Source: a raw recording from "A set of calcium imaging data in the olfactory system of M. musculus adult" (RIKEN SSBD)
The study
In vivo two-photon GCaMP imaging of the adult mouse olfactory system: sensory neuron cell bodies, their axon terminals in glomeruli, and mitral/tufted cell dendrites and cell bodies. The collection compares activity during nasal airflow (natural breathing, artificial sniffing, continuous flow) and during odors at several dilutions.

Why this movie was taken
It records mitral/tufted cell dendrites in olfactory bulb glomeruli, labelled with GCaMP6f (brighter when calcium rises), during artificial sniffing at 1 to 12 Hz over the full recording. Narrow strips are scanned at about 28 Hz to follow single sniff cycles. Both panels show the same 441 x 24 µm strip. Top: lightly smoothed fluorescence, fixed contrast. Bottom: dF/F against the mean of the whole movie, 5 µm blur; black no change, red +18%, yellow +48%, white +90% or more, blue -15%, cyan -30%. Zero is therefore not a resting baseline. The excerpt covers 12.0 to 32.0 s of 144 s, 0.034 s per frame, though only about half of the 589 frames are distinct. The sniff schedule is not recorded; any rate change is inferred from the signal. No motion or bleaching correction; detector offset not subtracted. Individual glomeruli are not labelled.

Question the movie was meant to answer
How does calcium in mitral/tufted dendrites behave, over time and across the strip, when the artificial sniffing rate is varied?

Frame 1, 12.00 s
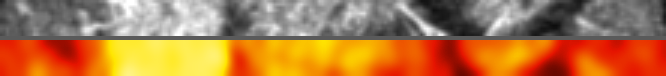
Mitral and tufted cells, the output neurons of the olfactory bulb, each send an apical dendrite into a glomerulus, where its tuft receives glutamate from sensory axons expressing one receptor type. Local interneurons shape that input. Airflow through the nose carries odor and, as known from other work, can also excite many sensory neurons mechanically, so each inhalation can drive a burst of input. GCaMP6f reports the resulting dendritic calcium, from synaptic entry and back-propagating spikes. Varying the artificial sniff rate tests whether the tufts follow each cycle or, as cycles crowd together, sum into a plateau or adapt. GCaMP6f's own decay will blur the fastest rhythms.

The strip crosses several patches of dendritic neuropil, probably separate glomeruli, divided by dark gaps; a thin oblique process, likely a dendrite, crosses near one gap. At this moment nearly all the neuropil is above its whole-movie mean. One bright, sharply bounded patch leads at roughly +50% or more, its broad neighbour is around +30 to +45%, and the outer tufts are mostly nearer +20%. Calcium is thus raised together but unequally, consistent with shared airflow drive and glomerulus-specific gain. The dim gaps change least, though uncorrected detector offset would mute them. One frame cannot separate a sniff peak from a sustained plateau.

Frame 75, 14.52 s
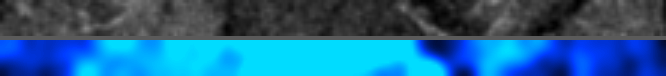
The tufts are cycling, not holding a plateau: calcium repeatedly rises in bursts and clears within about 0.4 s, as when the high state at 12.00 s falls below the movie mean everywhere by 12.41 s. Peaks near 12.0, 13.0 and 14.0 s would fit sniffing at about 1 Hz, leaving time between inhalations for calcium to be extruded.

The glomeruli are not in step. Near 12.85 s the broad patch is above its mean while its sharply bounded neighbour is in a trough; by 13.26 s the neighbour is near its mean and the broad patch is low, and at 14.11 s the neighbour is clearly higher. The broad patch thus seems to rise and fall earlier in each cycle, probably reflecting receptor-specific input latency or local inhibition. The earlier ranking at 12.00 s therefore mixed phase with gain.

At 14.52 s nearly all tufts are in a trough, the broad patch at -30% or lower.

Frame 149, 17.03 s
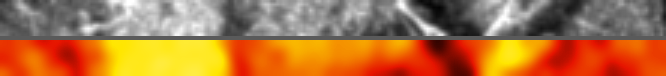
The tufts still cycle at what fits roughly 1 Hz: troughs at 15.37 and 16.63 s again take the main glomeruli to about -30%, so calcium clears between bursts with no sign of summation or adaptation.

The broad patch leads. At 14.93 s its dendrites reach about +50 to +75% while the sharply bounded neighbour is just passing its mean and the outer tufts remain below theirs. At 16.18 s the order is reversed: the neighbour and outer tufts are still raised, the broad patch already negative. At 17.03 s all are up together, the neighbour near +50% and the broad patch near +35%, resembling 12.00 s. These states fit early, late and middle phases of one repeating wave, with a lead of very roughly 0.1 s. Earlier sensory input to that glomerulus, or faster feedback inhibition ending its burst, could explain it.

The 12.00 s ranking is therefore corrected: the broad patch is not the weaker responder.

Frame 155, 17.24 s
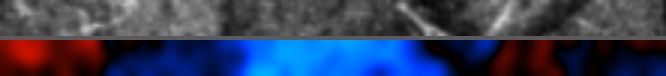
The inhalation-driven burst is ending and the tufts are clearing calcium, but each glomerulus on its own schedule. The broad patch is already falling at 17.03 s. It crosses its mean near 17.14 s and reaches about -22% by 17.24 s, its fall slowing as it nears the trough. The sharply bounded neighbour holds near +50% until about 17.07 s and crosses its mean only at about 17.22 s, roughly 0.09 s later. The outer tuft beyond it is still climbing meanwhile, from about +23% to a peak near +29% at 17.10 s, and remains above its mean at the end.

Once falling, the two main patches drop at similar rates, about 10% per frame. That points to a delayed end of input in the neighbour more than slower calcium removal. Sensory drive probably stops earlier in the broad patch, or local inhibition cuts it short sooner. The dendrites stay in place as they dim, so tissue movement is an unlikely cause.

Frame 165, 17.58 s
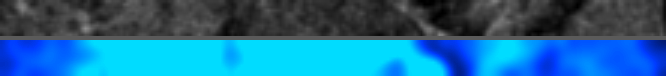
The burst has ended in every glomerulus and no new inhalation response appears by 17.58 s, but the tufts run down along different courses. The broad patch passes the -30% display limit by about 17.31 s, and its raw fluorescence keeps falling, to roughly -44% near 17.5 s, before turning slightly upward. Its sharply bounded neighbour reaches about -18% at 17.31 s and -29% at 17.37 s, pauses there for about 0.15 s, then sinks again to about -37% at 17.58 s. The outer tuft beyond it, last to fall, crosses its mean at about 17.28 s.

Calcium extrusion and GCaMP6f unbinding alone should give a smooth decay. The pause, shared by the tuft across the dark gap near -20%, suggests weak late input, perhaps linked to the outflow of air, that briefly slows the rundown. That cause is a guess, since airflow is not recorded. The thin oblique dendrites dim as well, so the drop is not confined to the tuft neuropil.

The outer tufts settle at only about -10 to -20%. Their peaks were also smaller, so they are probably modulated less by each sniff, although unsubtracted offset or unresponsive background could shrink their dF/F.

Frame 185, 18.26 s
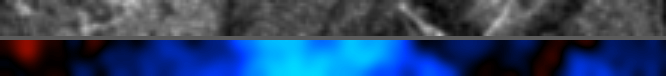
A new inhalation burst sweeps through the glomeruli and is already ending, 1.0 s after the last, so the 1 Hz rhythm continues. Before it, the two main glomeruli move in opposite directions: the broad patch's raw fluorescence climbs slowly from about -41% at 17.58 s to -25% by 17.82 s, while its sharply bounded neighbour drains from about -37 to -52%. Early weak input or release from inhibition could raise the broad patch, though a sniff-locked tissue shift of about 1 µm may contribute.

The broad patch then jumps to about +55% by 17.92 s, a steep rise suggesting synchronous sensory input and mitral/tufted firing. The neighbour is still mostly just below its mean then, reaching about +55% at 18.02 s as the broad patch falls. By 18.26 s the broad patch is near -25%, the neighbour only about -8%.

Onset and offset are thus both delayed in the neighbour, by roughly 0.1 s, while time above the mean is similar (about 0.3 s). That favours later input over the earlier alternative that inhibition merely cuts the broad patch short.

The oblique dendrite beside the broad patch brightens with it, whereas the one across the dark gap brightens later, so each probably carries its own glomerulus's timing.

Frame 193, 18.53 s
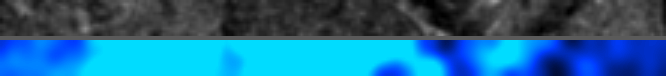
The inhalation burst has run out and the tufts are draining calcium into another shared trough, with no new response by 18.53 s. The broad patch reaches the -30% display limit first, near 18.29 s. Its sharply bounded neighbour falls from about -8% to near -25% by 18.36 s and hits the limit around 18.43 s. The outer tuft beyond it was still slightly positive at 18.26 s and declines only to about -15 to -20%.

Both main glomeruli enter this trough about 1 s after the last one, in the same order and with a similar lag. Such repeatability suggests a fixed delay belonging to each glomerulus, probably in its sensory input, rather than chance variation between sniffs.

The tuft across the dark gap sinks more slowly, from near its mean to about -25 to -30%, and its oblique dendrite dims with it. The farthest tuft barely moves from about -10%, so the outer tufts are not uniformly weak, as noted earlier. The narrow boundary between the main patches also falls less, consistent with sparser responsive dendrite there.

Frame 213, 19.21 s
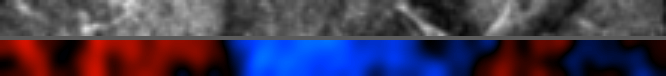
The next inhalation burst has swept through the tufts and is already fading, again about 1 s after the last. As before it, the broad patch's raw fluorescence climbs slowly, from about -43% at 18.53 s to -27% by 18.77 s, while its sharply bounded neighbour drains on to about -51%, so the quiet phase is not a flat shared floor. The broad patch then fires, reaching about +30% by 18.87 s and +60% by 18.97 s. The neighbour is still at its lowest at 18.87 s, then rises to about +40% across its full width within 0.1 s. Such a synchronous jump, stopping at the shared boundary, fits dendrites recruited together by common input to one glomerulus.

The tuft beyond the neighbour comes third, near its mean at 18.97 s and around +20 to +30% by 19.11 s. The tuft across the dark gap swings from about -30% to nearly +30%, so it is clearly sniff-modulated, while the farthest one moves only modestly.

By 19.21 s the broad patch is back near -15% while its neighbour remains about +10%. The order has thus survived another cycle, strengthening the case for glomerulus-specific delays, with calcium still clearing between bursts.

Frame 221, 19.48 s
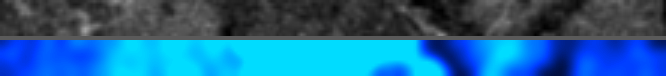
The tufts are clearing calcium after the inhalation burst, and no new response has begun by 19.48 s. The broad patch reaches the -30% display limit across most of its width by 19.31 s, following similar arrivals near 17.31 and 18.29 s, so the sniff period still looks close to 1 s. Its sharply bounded neighbour crosses its mean near 19.24 s, falls steeply to about -17% by 19.31 s, then slows and nears the limit by 19.45 to 19.48 s. It passes the same level roughly 0.1 s after the broad patch, so the lag has held again.

The oblique dendrite beside the broad patch dims early, its lower end near the limit by 19.38 s, while the one across the dark gap falls later with its tuft. This supports each carrying its own glomerulus's timing. A small spot at the broad patch's edge stays near -15%, probably less responsive neuropil. The outer tuft beyond the neighbour and the farthest one again stop at about -10 to -15%.

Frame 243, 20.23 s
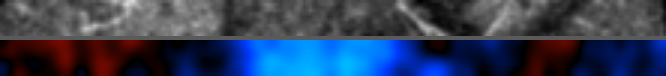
Another inhalation burst has run its course, again about 1 s after the last, and each tuft drained below its mean before it. The broad patch fires first: its dendrites leave the -30% floor after 19.72 s, reach about +15% by 19.86 s and nearly +50% by 19.99 s. At 19.86 s the sharply bounded neighbour and the tuft across the dark gap are still at the floor, yet both are clearly raised by 19.99 s. The oblique dendrite beside the broad patch brightens early with it, its counterpart later, as before.

At 20.10 s the broad patch has fallen to about +10% while the neighbour holds near +45%. The outer tuft beyond the neighbour only then peaks, at about +28%. Its peaks up to about 15.1 s were near +35 to +39%, whereas the two main patches have hardly weakened, so its response may be running down slowly, through adaptation or a small change of focus. The farthest tuft swings from about -10% to nearly +20%, suggesting modest sniff drive there too.

By 20.23 s the broad patch is near -20% and the others near their means. This closely matches 19.21 s, supporting stable glomerular delays without summation.

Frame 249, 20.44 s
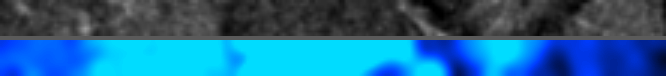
The tufts are again clearing calcium after an inhalation burst, and no new response begins by 20.44 s. Dendrites in the broad patch reach the -30% display limit by about 20.30 s, close to 1 s after the previous arrival, so nothing yet suggests a faster sniff rate. Their raw fluorescence goes on falling, to about -43% at 20.44 s. The sharply bounded neighbour slides from near its mean to about -22% by 20.33 s and about -31% near 20.40 s, a lag again approaching 0.1 s; in earlier cycles it sank to about -50% just before the next burst, so its drainage is probably unfinished.

Within the neighbour, dendrites nearest the broad patch go negative slightly before those farther away. Across the 1 Hz cycles so far this gradient averages only about 15 ms over tens of micrometres, more distance than the 5 µm blur explains; out-of-focus light or uneven local inhibition may contribute.

The tuft across the dark gap drains to about -25% by 20.40 s, while the tuft beyond the neighbour falls to only about -15% and the farthest to roughly -10%. This fourth similar shutdown shows a repeatable clearance between sniffs, in which each glomerulus needs well over half a second to reach its lowest calcium.

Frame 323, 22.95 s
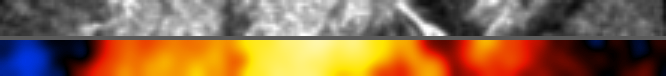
The tufts switch from one burst per second to two, as expected if the artificial sniffs now come twice as fast, and calcium no longer drains fully between bursts. The old cycle holds through the burst that starts in the broad patch at about 21.84 s; both main glomeruli were low at 21.69 s, and at 22.10 s the sharply bounded neighbour (about +42%) outlasts the fading broad patch (about +12%). The next bursts start at about 22.36 and 22.85 s, only 0.5 s apart.

At 22.54 s, when a 1 Hz trough was due, every tuft is above its mean, with the neighbour near +60% and the broad patch near +30%. At 22.95 s the broad patch is at about +60% again while the neighbour still climbs through +35%. Between these bursts calcium does fall, but less far: the broad patch to about -30% and the neighbour to only about -22%, against roughly -43 and -53% at 1 Hz.

Peaks are hardly higher than before, so bursts do not stack. The new input probably arrives before calcium extrusion and GCaMP6f decay have finished, leaving a raised floor under each response. The broad patch still leads: at 22.95 s the outer tuft beyond the neighbour is at about -7% and the farthest tuft near its mean.

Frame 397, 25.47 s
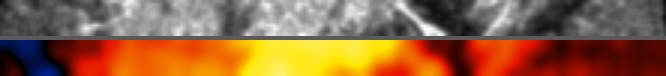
The tufts follow single sniffs at 2 Hz, with bursts beginning in the broad patch every 0.50 s from 22.85 to 25.36 s, and each burst starts from calcium that has not fully drained. The broad patch still peaks at about +55 to +65% but now falls only to about -28%, and the sharply bounded neighbour peaks near +55 to +60% and falls only to about -22 to -28%. At 1 Hz their floors were about -43 and -53%. Mean calcium over a cycle therefore rises, from about -10% in both at 1 Hz to roughly +10 to +17% in the broad patch and mostly +16 to +23% in the neighbour.

Up to the next burst, calcium declines along the same course as at 1 Hz. Clearance has not slowed; the next inhalation simply interrupts it. Because peaks do not grow in the two main patches, the raised floor is carry-over without stacking of bursts, perhaps because each inhalation adds less calcium or the indicator responds less steeply.

The glomerular lag survives: at 24.21 s the neighbour and outer tufts are up while the broad patch is about -14%, and the neighbour still rises about 0.07 s after it. The lower end of the oblique dendrite beside the broad patch no longer falls much below its mean, although it reached the -30% limit in every 1 Hz trough.

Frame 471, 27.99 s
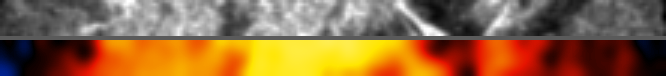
The tufts keep following each sniff at 2 Hz, but the raised calcium of the sharply bounded neighbour is slowly relaxing. Its peaks ease from about +55% at 25.0 s to +48 to +50% and its troughs from about -24 to -30%, so its cycle mean falls from near +18% to about +8 to +12%. The broad patch stays steady, peaking at about +54 to +60% and falling to about -28 to -31%. Input adaptation or growing inhibition confined to some glomeruli could explain this. Bleaching should have dimmed the broad patch as well; a slow tissue drift of under 1 µm is a less easily excluded cause.

Within each cycle the broad patch rises first, for example to about +16% at 25.88 s while the neighbour is in its trough near -28%. The neighbour follows about 0.07 s later and ends about 0.09 s later, nearly the same lags as at 1 Hz, as a fixed input delay predicts; they now fill twice the share of the cycle. The outer tuft beyond the neighbour comes last, about 0.12 s behind the broad patch, and is near its mean when that patch is high (27.99 s).

The broad patch's floor still lies well above the roughly -43% it reached at 1 Hz, so calcium extrusion and GCaMP6f decay do not finish between sniffs.

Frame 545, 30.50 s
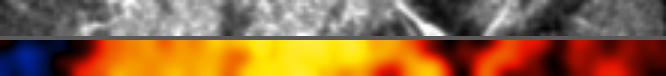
The tufts keep answering each sniff separately at 2 Hz, while the later-responding glomeruli go on weakening. The sharply bounded neighbour's peaks fall from about +48% to +42 to +45%, with troughs near -31%. The outer tuft beyond it drops from peaks above +20% to about +13 to +21%. The broad patch still peaks at +53 to +59% and falls to about -30%. Such selective decline argues against uniform bleaching and fits glomerulus-specific adaptation or inhibition, though slow drift of the tissue remains possible.

The broad patch still leads: it is near +25% at 28.39 s while its neighbour sits at about -31%, and it has fallen to its mean at 29.65 s while the neighbour and the outer tuft beyond it hold about +18%.

The lower end of the oblique dendrite beside the broad patch rises early with it but remains near +20% at 29.65 s, after the patch has faded. A thick trunk, with less membrane per volume, would probably extrude calcium more slowly; another cell's timing or slight tissue shift at this bright edge could also explain it.

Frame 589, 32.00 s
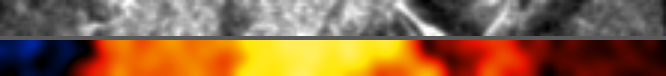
The tufts are following each sniff at 2 Hz, with bursts starting in the broad patch at about 30.87, 31.37 and 31.87 s. Its dendrites swing between about +52 to +60% and -27 to -30%, without progressive change. The sharply bounded neighbour has settled at peaks of about +44% and troughs near -30%, so its earlier decline has levelled off. The outer tuft beyond it is weaker still, peaking at only about +11 to +15% and averaging just below its mean, although the sniff rate has not visibly changed.

The neighbour drains later: at 30.78, 31.25 and 31.76 s, when the broad patch is at about -21 to -25%, it has reached only -5 to -12%. The outer tuft is near or below its mean when the broad patch peaks, so it still lags. Both main patches are re-excited before reaching the depth seen at 1 Hz.

The oblique dendrite's lower end rises with the broad patch yet stays close to its mean in each of those three low states, well above its level in 1 Hz troughs. This repetition favours slower calcium clearance in a thick trunk, though sniff-locked tissue shift of about 1 µm remains possible.

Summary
Mitral/tufted dendrites in each glomerulus receive glutamate from sensory axons, probably driven here by airflow, and GCaMP6f reports the resulting calcium. From 12.0 to about 22.3 s the tufts fired one calcium burst every 1.0 s. Each burst rose within 0.1 to 0.2 s and lasted about 0.3 s above the mean. It then drained; raw fluorescence shows the broad patch falling to about -43% and then climbing slowly before the next burst, while its sharply bounded neighbour sank to about -53% just before firing.

The broad patch responded first, its neighbour about 0.08 s later, and the outer tuft beyond that last, about 0.13 s behind. Onset and offset were both delayed, favouring later input over earlier inhibition.

At about 22.36 s the rhythm doubled to 2 Hz. Each sniff still gave a separate burst in the same order, but the next burst now interrupted the drainage, so troughs rose to about -28% in the broad patch and -22% in the neighbour. Over the following 7 s the neighbour's peaks eased from about +60 to +44% and its troughs to about -30%, and the outer tuft weakened too, while the broad patch held steady.

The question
At an inferred 1 Hz and then 2 Hz, dendritic calcium follows individual sniffs. Doubling the rate raises the floor and the cycle mean (from about -10% to roughly +10 to +20% in the main patches) with hardly any growth in peaks. Calcium decays along the same course at both rates, so the carry-over reflects a shorter interval rather than slower clearance. Across the strip, glomeruli keep their order and nearly their lag in seconds, so at 2 Hz the outer tuft is low when the broad patch peaks (22.95, 32.00 s). The late responders then decline and the broad patch does not.

The movie answers only partly. This excerpt shows two rates, neither recorded independently. Whether tufts sum into a plateau or adapt further toward 12 Hz is not shown. The whole-movie mean and unsubtracted offset hide absolute resting calcium.

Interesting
1. Adjacent glomeruli keep a lag of about 0.07 to 0.09 s at both rates, so their phase offset doubles with sniffing rate. This could reflect receptor-specific input latency, receptor location in the nose or local inhibition. I am confident of the order and of the nearly constant lag, less so of the cause. Imaging sensory axon terminals in the same glomeruli, with recorded airflow and then blocked inhibition, would locate the delay.

2. After the rate doubled, the sharply bounded neighbour and outer tuft declined for several seconds while the broad patch did not. Receptor adaptation or glomerulus-specific inhibition could do this, and sparing of the broad patch argues against uniform bleaching. The outer tuft was already weakening at 1 Hz, and the tissue drifted about 1 µm, so confidence in adaptation is moderate to low. Returning to 1 Hz, with a calcium-insensitive marker, would test it.

3. In the 1 Hz quiet phase the broad patch climbed before its burst while the neighbour paused and then drained further. Weak early or outflow-linked input, or inhibition, might cause this; sniff-locked movement might contribute. Confidence is moderate that the shapes differ and low about cause. Recorded airflow would time the changes.

4. The lower end of the oblique dendrite beside the broad patch rose with the patch but stayed near its mean in the 2 Hz lows, after draining to the -30% limit at 1 Hz. A thick trunk may clear calcium slowly. Confidence is low, because tissue shift could mimic this. A calcium-insensitive red marker and single-cell imaging would separate them.

